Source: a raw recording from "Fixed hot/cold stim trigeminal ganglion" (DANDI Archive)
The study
Larval zebrafish were imaged by two-photon microscopy while flowing water was warmed and cooled in a fixed sequence, to ask how neurons respond to hot and cold. The target was the trigeminal ganglion, which holds the somatosensory neurons of the head; the description also names the lateral hypothalamus.

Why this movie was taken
It is one of several planes from fish 45 (6 days post fertilisation, nac -/-; Elavl3-H2B:GCaMP6s), each with its own run; this is plane index 2. Nobody chose it for what it shows. Neuronal nuclei carry the indicator, brighter as calcium rises. The field may include neighbouring brain and ganglia; no structures are labelled. 'vglut' in the file name may mean an unlisted second label. Single grey panel, 198 frames of 5.4 s (13 raw frames averaged), 0-1073 s, so fast events are blurred. Pixels 0.434 µm, field about 167 µm. Fixed contrast; no motion or bleaching correction. Sideways or depth shifts can mimic activity. Water: about 24 °C, cooled to 18.7 by 79 s, 25 by 107 s, 30 at 165-177 s, 33.5 at 229 s, about 32 to 319 s, 18 at 414-499 s, 25 at 544-628 s, 32 at 662-733 s, 24 by 869 s, 18 at 925-971 s, 28.5 at 1010 s, 25.4 at 1053 s, 31 at the end.

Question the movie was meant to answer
Does fluorescence of individual nuclei change with water warming or cooling, in which cells and when, as distinct from tissue movement?

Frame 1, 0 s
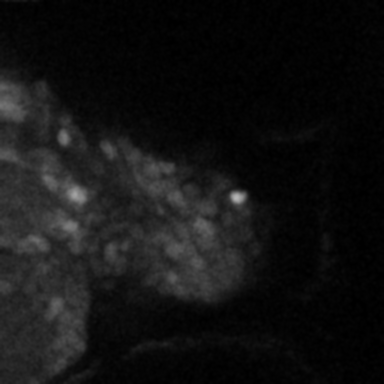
The sensory neurons of the larval head probably make up the wedge of packed nuclei lying beside the brain. Its position and shape suit the trigeminal ganglion, though nothing is labelled and neighbouring cranial ganglia could contribute. The larger mass with brighter nuclei scattered along its margin is probably brain, its dimmer interior perhaps neuropil or weakly labelled cells.

In other work, trigeminal neurons send one branch into the head skin and another into the hindbrain. Heat can open TRPV1 in skin endings; Trpa1b seems dispensable, since zebrafish larvae lacking it still avoid 37.5 °C and their sensory neurons still respond to strong heat (PMC12633415). The resulting spikes admit calcium through voltage-gated channels. Some of that calcium reaches the nucleus, where H2B-anchored GCaMP6s reports it slowly, smoothing bursts over seconds. Cooling may excite other cells or silence warm-driven ones, and brain neurons may respond to the ganglion's input.

At about 24 °C, before the first cooling, most ganglion nuclei are dim and similar, consistent with low resting calcium. One nucleus at the ganglion's outer edge is far brighter, as are a few at the brain margin. These may be tonically active, but strong indicator expression or an unhealthy, calcium-loaded cell would look the same. Only changes timed to temperature, without neighbours shifting together, can separate these.

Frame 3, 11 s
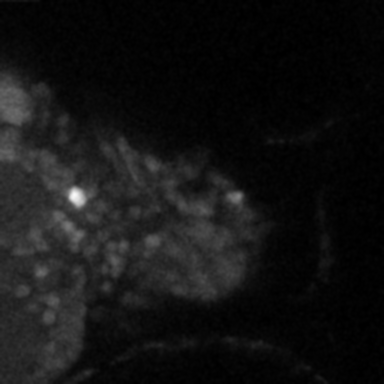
The head tissue is moving through the focal plane, so most of this interval's change probably reflects different cells coming into view rather than neurons changing their calcium. Across ganglion and brain together, nuclei seen at the start fade while others sharpen. An unlabelled gap, perhaps a vessel or cells without indicator, opens near the ganglion's outer border, and thin streaks, possibly elongated nuclei or processes along a nerve, emerge at its front-facing or rear-facing edge. The larva may be settling in its mount or being nudged by flow or temperature change; the frames cannot say which.

The brain-margin nucleus brightens steadily while the ganglion's outer-edge nucleus dims. Calcium could rise in one and fall in the other, but each cell entering or leaving focus explains both just as well. Neither can yet be called a cooling response, and the first frame is an unsafe baseline for these cells.

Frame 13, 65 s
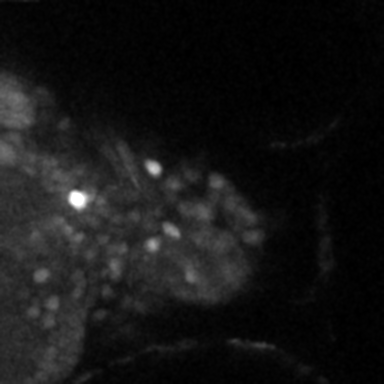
A few sensory neurons in the ganglion are probably being excited as the water cools toward 18.7 °C. A nucleus at the ganglion's margin beside the thin streaks was already visible and dim at 11 s. It brightens from about 38 s, near 23 °C, and has nearly trebled by 49 s, while the streaks hardly change. A second, on the ganglion's brain-facing side, rises more modestly over the same period. These two stay identifiable, so calcium entry explains them better than motion.

An elongated neighbour and a deeper nucleus join from about 54 s. The staggered onsets could mean different cold thresholds. However, the later two were indistinct beforehand, and outer nuclei sharpen as the tissue drifts slightly, so focus may contribute.

Most other ganglion nuclei stay dim, arguing against a general effect of cooling on the indicator. The cold sensor is unknown here: zebrafish have lost TRPM8 (PMC4614861), so cold-closed potassium channels are one guess. The brain-margin nucleus is too bright for the display to show changes in its peak, but a nucleus touching it brightens steadily from about 49 s, so a brain neuron may also be responding. Dimming of these candidates during rewarming would support a cold response.

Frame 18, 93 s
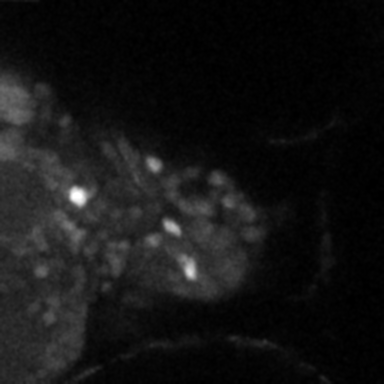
The ganglion-margin neuron beside the streaks is probably losing its cold drive as the water rewarms. Its nucleus stays brightest from about 71 to 82 s, around the 18.7 °C minimum, then dims by 87 s and clearly by 93 s. Once spiking slows, pumps and exchangers would clear calcium; the slow nuclear indicator would lag this. The timing supports a cold response, though not proof. Two outer-edge neurons follow a similar course a little later, about doubling by 82-87 s and falling again by 93 s while most of their neighbours stay flat. The nucleus touching the brain-margin nucleus also peaks at 76 s and loses most of its rise by 93 s, so a brain neuron probably shares the response.

The ganglion's brain-facing nucleus fades earlier, by about 82 s. A nearby nucleus in the gap between brain and ganglion fades by a similar fraction, so loss of focus is likelier than adaptation.

The elongated neighbour brightens through 93 s, while the deeper nucleus dips at 76 s and then becomes strong by 87 s. Those two do not fit a simple cold response; they may be warming-driven or slow to recover. Tissue drift of a micrometre or two limits all of this. A further nucleus near the brain-margin nucleus flashes at 71-82 s.

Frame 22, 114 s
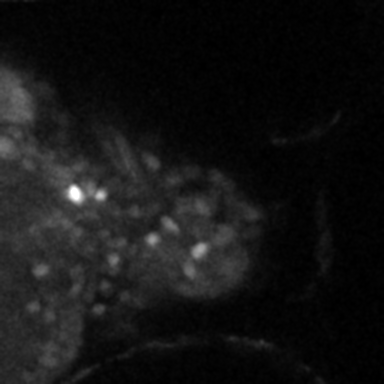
The cold-driven sensory neurons are probably falling silent one after another as the water passes 25 °C. The ganglion-margin neuron fades further by 103 s and stays dim, the two outer-edge neurons are back at their starting brightness by about 103 s, and the elongated neuron dims from about 98 s and the deeper one from about 103 to 114 s. My earlier suggestion that these last two might be warming-driven now looks unlikely: they better fit cold-excited cells with slower recovery, perhaps from longer firing or slower calcium clearance.

The brain-facing nucleus instead brightens from about 109 s. A nearby nucleus in the gap brightens with it by a similar fraction, so focus explains this better than warming.

By 114 s a nucleus appears beside the deeper neuron, another near the brain-margin nucleus, and several more sharpen between brain and ganglion. Warm-activated firing is possible, but outer ganglion nuclei blur meanwhile, so a depth shift probably contributes to these appearances and may exaggerate the latest dimming. The one near the brain-margin nucleus had also flashed at 71-82 s in the cold, which argues against a simple warm response. The nucleus touching the brain-margin nucleus has returned to its pre-cooling level by about 98 s, completing a rise and fall that matches the cold.

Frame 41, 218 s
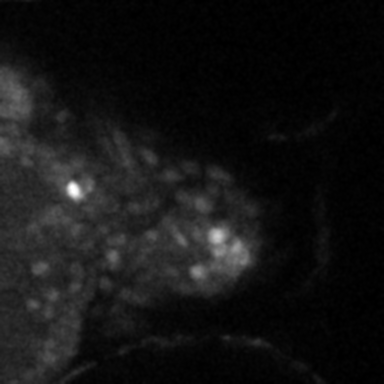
A group of sensory neurons in the outer part of the ganglion is probably being recruited by heat. These nuclei are still dim at 212 s but several are bright by 218 s, as the water climbs from about 31.8 to 32.7 °C. Their clustered, near-simultaneous onset suggests a shared heat threshold, or one brief shared trigger. TRPV1 in their skin endings is a plausible but untested source of the drive; in other work 31.5 °C is already mildly aversive to larvae (PMC12633415).

Before this, the ganglion had quietened. The deeper neuron is already dim by about 120 s; the nucleus that appeared beside it at 114 s holds until about 147 s and fades by 185 s, and a third lights only briefly around 120-136 s. The brain-facing nucleus also fades toward 218 s, so my suggestion that warming excited it looks unlikely.

A nucleus in the dark gap between brain and ganglion lights at 191-196 s, as the water dips from 30.3 to 28.8 °C, but brain nuclei change focus at that moment.

The tissue shifts by about half a micrometre at 218 s and a thin nucleus comes into view, so focus contributes. It is unlikely to explain the whole cluster, because the brain and the ganglion's other nuclei change far less. Dimming on cooling would be the test.

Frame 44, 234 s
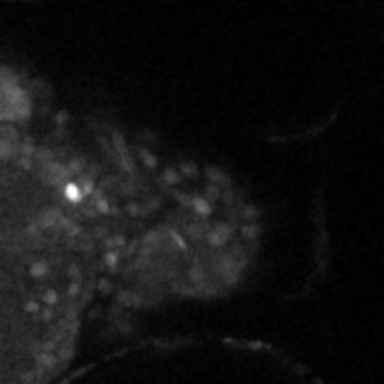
The outer group of sensory neurons probably fired only a short burst, and calcium is now being cleared from their nuclei while the water is still hot. Most of the cluster has dimmed sharply by 223 s and almost merges with the ganglion background by 229 s, just as the water peaks at 33.5 °C. The uppermost neuron fades a little later than its neighbours.

My earlier reading of a shared heat threshold now looks too simple, because cells held on by absolute temperature should have stayed bright. Adaptation, or sensitivity to the warming itself, could explain the early decline. So could a brief touch or movement exciting mechanosensory cells together, since the tissue shifted near onset. The thin nucleus sharpens as the cluster fades, so focus may exaggerate the loss.

Beside the brain-margin nucleus, another nucleus brightens by 223 s and persists, somewhat dimmer, to 234 s. It could be a responding neuron or one entering focus. The brain-margin nucleus itself remains very bright.

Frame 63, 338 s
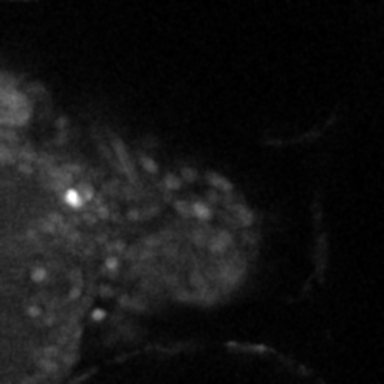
The outer cluster of sensory neurons fires again at 261 s, although the water is settling at 32 °C and no longer warming. Several nuclei in the same positions as at 218 s brighten together within one averaged frame, about half as strongly, and fade by 272 s, while brain nuclei change little and the tissue barely moves. Heat therefore need not be rising to trigger this group, yet it stays quiet for the rest of the hold. Intermittent drive ended by adaptation would fit, as would brief struggling or touch.

The neuron near the brain-margin nucleus flashes around 272 and 299 s in the same steady heat, so it follows no temperature step.

As cooling begins, the gap nucleus between brain and ganglion brightens again: it is indistinct through 305 s, faint by 321 s and bright by 338 s, when the water is near 30 °C. If calcium is rising, this neuron responds to falling temperature, or to relief from heat, well before true cold. The ganglion-margin neuron beside the streaks has not visibly responded, consistent with its needing colder water.

Drift remains a rival explanation: the tissue has moved a micrometre or two, the thin nucleus is lost by 267 s and one brain nucleus fades. However, a nearby nucleus at the ganglion's brain-facing side stays steady. Persistence through cooling would strengthen the case.

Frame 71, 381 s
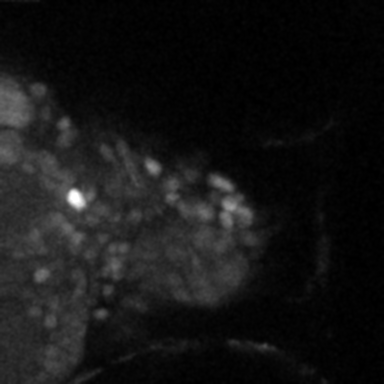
The cooling water is probably recruiting ganglion sensory neurons one after another. At the ganglion's outer edge, one nucleus becomes distinct by 354 s, its neighbour strengthens from about 365 s, and both are bright by 376 s; an elongated nucleus on the margin brightens most at 381 s. Cooling runs from about 27 to 23 °C meanwhile. Such staggering suits differing thresholds better than a single touch, and firing would load calcium into each nucleus over seconds.

The ganglion-margin neuron beside the streaks also brightens again from about 376 s while the streaks change little. This second response to cooling strengthens its reading as cold-excited. A nucleus at the inner rim of the ganglion's dark space starts to rise at the same time.

The gap nucleus loses about a third of its brightness by 349 s but remains visible at 381 s. A response to the first fall in temperature that then adapts would fit, though focus could too. Nuclei near the brain sharpen as others blur, so a depth shift contributes, particularly for outer cells that were indistinct beforehand. These outer-edge cells lie roughly 10 µm from the nearest of those bright at 218 s, so they are probably different neurons.

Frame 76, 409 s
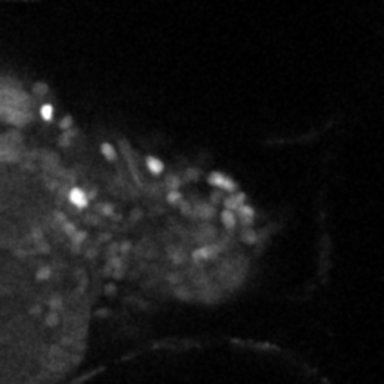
Cooling from about 23 to 19 °C is probably recruiting a further set of neurons with colder thresholds. The clearest lies outside the main ganglion, at the brain's edge: its nucleus is faint at 381 s, distinct by 392 s, bright by 398 s and among the brightest by 409 s. Its immediate neighbours barely change, so calcium entry during strong firing explains this better than drift. It could belong to another cranial ganglion or be a displaced sensory neuron.

A nucleus on the brain-facing side of the streaks climbs more slowly from about 398 s, while the ganglion-margin neuron brightens further, strengthening its cold-excited reading.

The elongated outer neuron stays bright, but one in the adjacent cluster dims by 409 s, perhaps adapting or preferring milder cooling. A nucleus deep in the ganglion and another near the brain-margin nucleus emerge only by 409 s; slight drift could contribute to these and to the cluster's change. Persistence through the 18 °C hold would separate sustained cold coding from responses to falling temperature.

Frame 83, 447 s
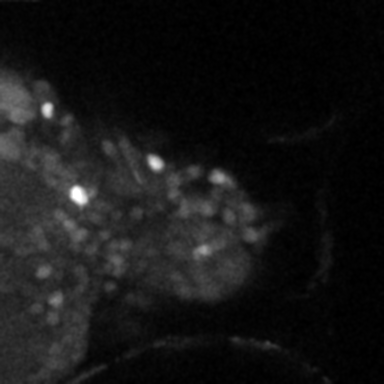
The cold-driven neurons are separating into sustained and transient types as the water is held near 18 °C. The ganglion-margin neuron beside the streaks stays bright throughout, and the brain-edge neuron stays strong until a modest dip at 447 s. Continued firing would explain this, although slow calcium clearance may prolong it, so both probably signal cold itself.

The neuron on the brain-facing side of the streaks instead fades steadily from about 414 s and is dim by 436 s, while the streaks beside it hardly change. The outer cluster also declines. The elongated outer neuron dims more slowly and unevenly, suggesting that it was two neighbouring nuclei, one fading sooner. With temperature held steady, these cells probably adapt or respond mainly to falling temperature.

The deep nucleus dims and then recovers by 447 s, and a brain nucleus sharpens as the tissue shifts by about a micrometre. Focus may explain both, and may exaggerate the cluster's loss. The brain-margin nucleus remains very bright.

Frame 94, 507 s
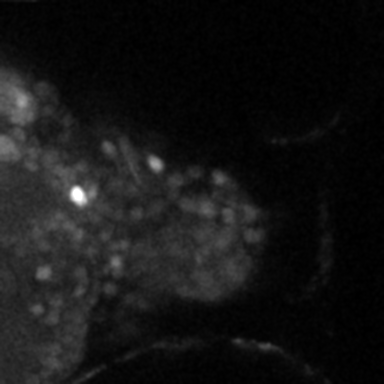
The brain-edge neuron is probably adapting to sustained cold. Its nucleus dims through 458 and 468 s, is faint by 479 s and is lost by 485 s, all before rewarming begins at about 499 s. Declining firing would let pumps clear its calcium. This corrects my view that it signals cold itself: it looks like a slowly adapting cell. However, a dim neighbour softens too and other brain nuclei come and go, so a depth shift may hasten its loss.

The ganglion-margin neuron adapts only in part. It loses over a third of its remaining rise between 447 and 479 s while the cold is steady, then holds a plateau to 501 s and is still clearly bright at 507 s, when the water is about 18.5 °C. That plateau makes it the best candidate for sustained cold coding.

The deep ganglion nucleus holds until 468 s, then fades and merges with its surroundings by 507 s; adaptation or focus could explain this. An outer-cluster nucleus brightens from about 479 to 496 s and then fades, so it tracks neither the steady cold nor the rewarming clearly. The neuron on the brain-facing side of the streaks reappears faintly from about 501 s. The brain-margin nucleus is unchanged as far as its clipped brightness can show.

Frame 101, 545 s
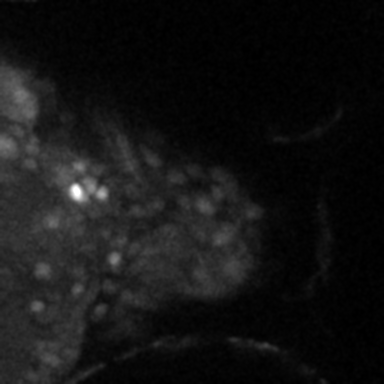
The ganglion-margin neuron is probably losing its cold drive again as the water rewarms from about 19 to 25 °C. Its nucleus dims steadily from 512 s, is clearly weaker by 523 s and is faint by 534 s. Much of this loss comes while neighbouring nuclei and the streaks look unchanged, so falling calcium explains it better than drift. A second decline on rewarming, after a partly adapted plateau through the 18 °C hold, strengthens its reading as a sustained cold-coding cell.

A neuron near the brain-margin nucleus appears at 534 s and brightens through 545 s, near 25 °C. It might be excited by warming, but a nucleus in the same place also flashed at 71-82 s near 19 °C and at 272 and 299 s near 32 °C, so no single temperature explains it and spontaneous firing is likelier. The tissue also shifts in depth here: outer ganglion nuclei are replaced by others between 523 and 534 s, and the nucleus on the brain-facing side of the streaks is lost. The new cell's continued rise suggests calcium, but focus could produce it. The brain-margin nucleus stays very bright.

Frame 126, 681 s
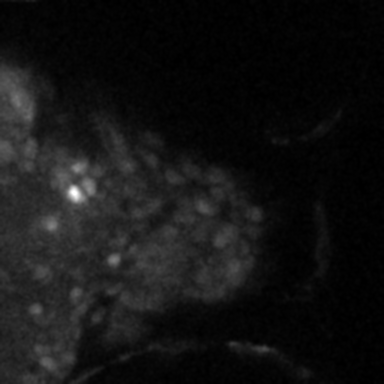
Heat is probably recruiting the outer cluster of ganglion sensory neurons a third time. Their nuclei are dim through 654 s; then several, with a separate cell further in, brighten together at 659 s as the water reaches about 31 °C, while brain nuclei and the streaks hardly change. The lit nuclei occupy the same places as at 218 and 261 s, which makes a chance touch unlikely. They have mostly faded by 664 s and are dim by 681 s despite continuing heat, so brief bursts ended by adaptation, or an intermittent trigger, fit better than steady heat coding.

The neuron near the brain-margin nucleus is lost by 566 s at a steady 25 °C, which weakens a warming-driven reading. An elongated nucleus in the gap brightens by 561-566 s, fluctuates, and fades from 610 s during the same hold, with no cooling to drive it. Brain nuclei exchange focus strongly at this time, and its shape differs from the rounder nucleus seen there at 338 s, so it may be another cell or another depth of the same one. The ganglion-margin neuron stays quiet, as expected of a cold-coding cell.

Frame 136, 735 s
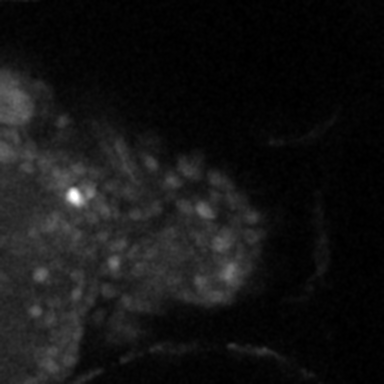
The outer cluster of ganglion sensory neurons probably fires in repeated bursts while the water stays near 32 °C. Its nuclei are dim at 697 and 703 s, several are bright together at 708 s, and they have mostly faded by 714 s. Brain nuclei and the rest of the ganglion hardly change during this burst, and the averaged tissue moves by less than 0.2 µm, so calcium entry explains it better than drift. With the temperature steady, the burst does not need warming.

Heat may instead bring these cells to threshold intermittently, with adaptation ending each burst. Alternatively, hot water may provoke struggling that excites mechanosensory neurons together; the averaged frames cannot show such brief movements.

Part of the cluster brightens again, more weakly, by 735 s as the hold ends. By then the tissue has shifted in depth: one brain nucleus is lost as another strengthens, so focus may contribute. A central ganglion nucleus brightens gradually from about 697 s, equally ambiguously. The brain-margin nucleus remains very bright.

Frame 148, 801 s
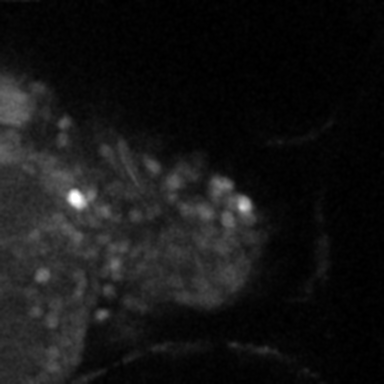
The outer cluster of sensory neurons fires one more burst at about 752 s, although the water has begun to cool and is near 31 °C. The nuclei lit at 735 s fade by 741 s; then several in the same places as before brighten weakly at 746 s and clearly at 752 s, and are gone by 757 s, while brain nuclei stay steady. Heat near 31 °C, rather than warming, therefore seems sufficient, though struggling remains possible.

Mild cooling then recruits other cells. The gap nucleus emerges at 763 s, peaks at 773-779 s and then dims, as the water passes from about 30 to 28.5 °C, close to its onset in the earlier cooling. This repeat revives the idea that it responds to falling temperature, though a nucleus there also brightened during the 25 °C hold.

At the ganglion's outer edge, one nucleus brightens by 784-790 s and several more by 801 s, one very strongly, near 26 °C. Calcium entry is plausible, but the streaks sharpen, new nuclei appear near them and near the brain, and inner nuclei soften, so a depth shift contributes. The strongest could even be the bright outer-edge nucleus of the first frame returning to focus. The ganglion-margin neuron shows no clear response, consistent with needing colder water.

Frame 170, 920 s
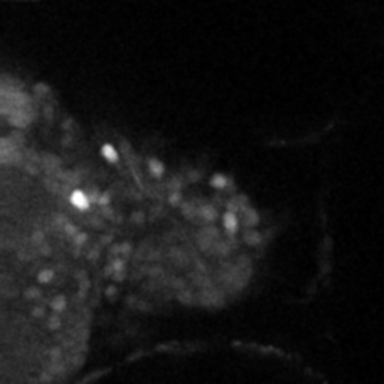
Cooling is again probably recruiting the ganglion's sensory neurons in temperature order. Two outer-edge neurons are very bright at 817-822 s, near 25 °C, one having strengthened since 801 s, but both fade by 839 s. Cooling slows about fivefold from 812 s, so their loss fits cells driven by falling temperature, or adaptation. An adjacent nucleus persists, so a brief calcium burst now explains the strongest cell better than a bright nucleus returning to focus.

Two neurons on the ganglion's brain-facing side then flash in turn: one at 850-861 s, near 24 °C, and one deeper at about 882-904 s, near 22-20 °C.

The neuron on the brain-facing side of the streaks is dim at 882 s but very bright by 899 s, near 21 °C, while the streaks hardly change, probably repeating its response of about 398 s. The adjacent outer-edge neuron strengthens further by 893 s, the elongated outer neuron brightens from about 904 s, and the ganglion-margin neuron modestly by 920 s, near 19 °C. Around 850 s the brain was in much the same focal plane as in the earlier cold hold, yet the two neurons beside the streaks were dim at 24 °C, so focus alone cannot make their cold responses.

A nucleus near the brain-margin nucleus also emerges at 920 s.

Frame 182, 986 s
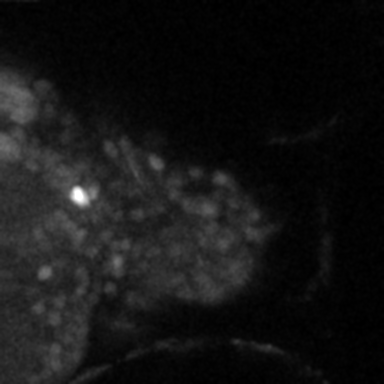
The cold-driven sensory neurons again separate into adapting and more sustained types during the second 18 °C hold. The neuron on the brain-facing side of the streaks stays very bright to about 942 s, weakens by 953 s, and is dim by 964 s, before rewarming begins at about 971 s. The outer-edge neuron that had persisted through the milder cooling follows a similar course, merging with its surroundings by 964 s, and the elongated outer neuron declines sooner, from about 931 s. Because the cold is steady, adaptation or sensitivity to falling temperature explains these losses better than rewarming; the neuron beside the streaks and the elongated one declined in the first hold too.

A nucleus at the inner rim of the ganglion's dark space brightens from 920 s, peaks at 931-942 s and fades through 964 s. It was bright from about 392 to 425 s in the first hold's cooling as well, so it probably joins this adapting group.

The ganglion-margin neuron holds from about 937 to 970 s, then loses roughly 70% of its rise by 986 s, as the water reaches about 21 °C. This third loss on rewarming supports sustained cold coding. The nucleus that emerged near the brain-margin nucleus at 920 s is lost by 931 s. Nuclei around the dark space sharpen by 964 s, so a depth shift may exaggerate the outer losses.

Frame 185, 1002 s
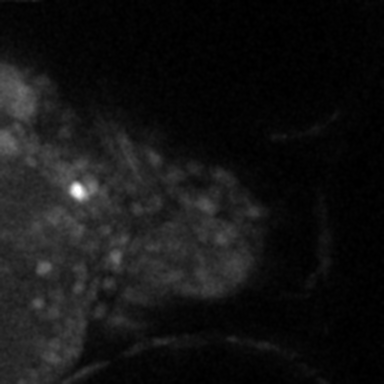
The ganglion-margin neuron beside the streaks is probably losing the last of its cold drive as the water warms from about 21 to 27 °C. Most of its rise had gone by 986 s, and its nucleus is near its resting brightness by 1002 s. The course resembles its earlier declines on rewarming, with the slow nuclear indicator trailing the drop in firing.

This final part is less clean than the decline after the first cold hold, because the tissue moves by about 2 µm, mostly after 991 s, and changes depth. Outer-edge ganglion nuclei soften together, the already dim nucleus on the brain-facing side of the streaks is lost, and a faint nucleus appears beside the brain's edge. Focus therefore probably exaggerates the margin neuron's last loss.

No ganglion neuron is clearly recruited by the warming so far, and the outer cluster stays dim, as expected below the 31-33 °C at which it fired before. The brain-margin nucleus remains very bright.

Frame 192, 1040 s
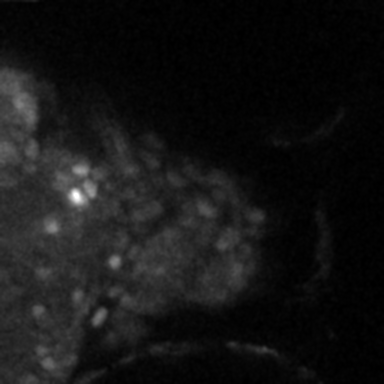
The head tissue is probably sliding through the focal plane again, so most changes here reflect different cells coming into view rather than thermal responses. The water peaks near 28.5 °C at about 1010 s, and the ganglion changes little through 1013 s. From 1024 s, nuclei sharpen beside the brain-margin nucleus and deeper in the brain, while another brain nucleus fades by 1035 s and the streaks blur. Changes in both directions across brain and ganglion fit displacement better than shared calcium entry.

An elongated nucleus in the dark gap between brain and ganglion is faint at 1029 s, distinct by 1035 s and brighter by 1040 s, as the water cools to about 26 °C. If it is the earlier gap nucleus, this could be another response to falling temperature, but its appearance during the shift weakens that case. The same shift weakens calcium readings of cells that emerged near the brain-margin nucleus.

The ganglion-margin neuron stays dim, as expected without strong cold, though it also softens. No outer cluster burst appears.

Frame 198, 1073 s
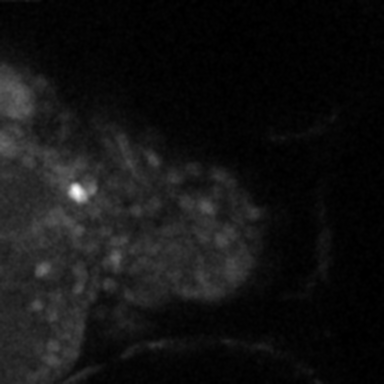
The head tissue is probably still moving in depth, which hides any response to the final warming. Across brain and ganglion together, the nucleus next to the brain-margin nucleus and one deeper in the brain fade by about 1062 s, while another brain nucleus sharpens and the tissue shifts by roughly 2 µm.

The gap nucleus dims from 1051 s and is lost by 1068 s. That matches the turn from cooling to warming near 1053 s, but its complete loss amid the shift makes this weak support for a falling-temperature response.

A nucleus beside the streaks, possibly the ganglion-margin neuron, grows distinct from 1062 s. Cold cannot be driving it as the water warms toward 31 °C, and the streaks sharpen too, so focus is likelier.

The outer cluster shows no burst; the water has only just reached the 31-33 °C at which it fired before. The brain-margin nucleus stays very bright to the end, but its brightness is clipped by the display, so its peak cannot be read. Its bright area has tended to be larger in cold water and smaller in warm, which calcium or the accompanying depth shifts could cause; high expression or an unhealthy cell remains possible.

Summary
The probable trigeminal ganglion contains sensory neurons that seem to split temperature between different cells. Skin-ending channels would drive spikes, and calcium reaching the nucleus brightens H2B:GCaMP6s, with a lag.

Cooling recruited neurons in a staggered order. The ganglion-margin neuron beside the streaks brightened in all three coolings, reaching half its rise near 22 °C in the first two and, more weakly, near 19 °C in the third. It adapted partly in the first long hold, kept a plateau in both, and dimmed on each rewarming. The neuron on the brain-facing side of the streaks, seen in the last two coolings, faded while cold continued, as did the elongated outer neuron and one at the rim of the ganglion's dark space. The brain-edge neuron lasted longer in the first hold, but was gone by 485 s. Outer-edge neurons fired briefly during milder cooling (801-822 s) and stopped as the cooling slowed. A brain nucleus touching the very bright brain-margin nucleus rose and fell with the first cooling only.

Heat of 31-33 °C coincided with short bursts in an outer cluster at 218, 261, 659, 708 and 752 s, with a weaker one at 735 s. Most other nuclei changed little, apart from drift. By 1073 s the ganglion was mostly quiet, although the tissue was shifting in depth.

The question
Partly. Individual nuclei do change with temperature. The ganglion-margin neuron is the best case: it rises with three coolings and falls with three rewarmings (38-103, 376-534 and 910-1002 s). The neuron on the brain-facing side of the streaks responds at 398 and 899 s. Focus is a real rival, because the tissue's depth itself partly follows water temperature; but around 850 s the focal plane resembled that of the first cold hold while both of these neurons were dim at 24 °C. The outer cluster's heat bursts are almost certainly real: the same nuclei light each time while the brain stays steady and the tissue barely moves in most of them. They occur only in hot water, but do not follow temperature closely, and struggling could cause them. Drift obscures 0-11 s and 1024-1073 s, and leaves the gap nucleus and the flashing cell near the brain-margin nucleus unresolved. The brain-margin nucleus itself is clipped by the display and cannot be judged. Cell identities across the three coolings are inferred from position.

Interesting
1. Cold neurons differ in persistence. The margin neuron keeps a plateau through 18 °C while others fade, which could separate cold level from cooling onset. I am fairly confident, less so for cells affected by drift. Repeated steps and holds with volumetric, motion-corrected imaging would test it; cytoplasmic GCaMP would show whether nuclear calcium lags.

2. The outer cluster bursts together at 31-33 °C, whether the water is warming, steady or just starting to cool, and falls quiet between bursts. Two other planes of the same larva show similar brief bursts at 28-33 °C and none in the cold holds. Intermittent heat drive with adaptation is possible, as is struggling that excites mechanosensory cells. I am confident in the bursts and unsure of the cause. Tail tracking, paralysis, touch stimuli and trpv1 mutants would help.

3. The gap nucleus brightens as water cools from about 30 °C, and outer-edge neurons from about 28 to 25 °C. They could signal falling temperature or relief from heat. My confidence is low to moderate, because focus shifts at 801 s and a gap nucleus was also bright at a steady 25 °C (566-604 s). Cooling from several starting temperatures and at several rates would separate direction from absolute temperature.

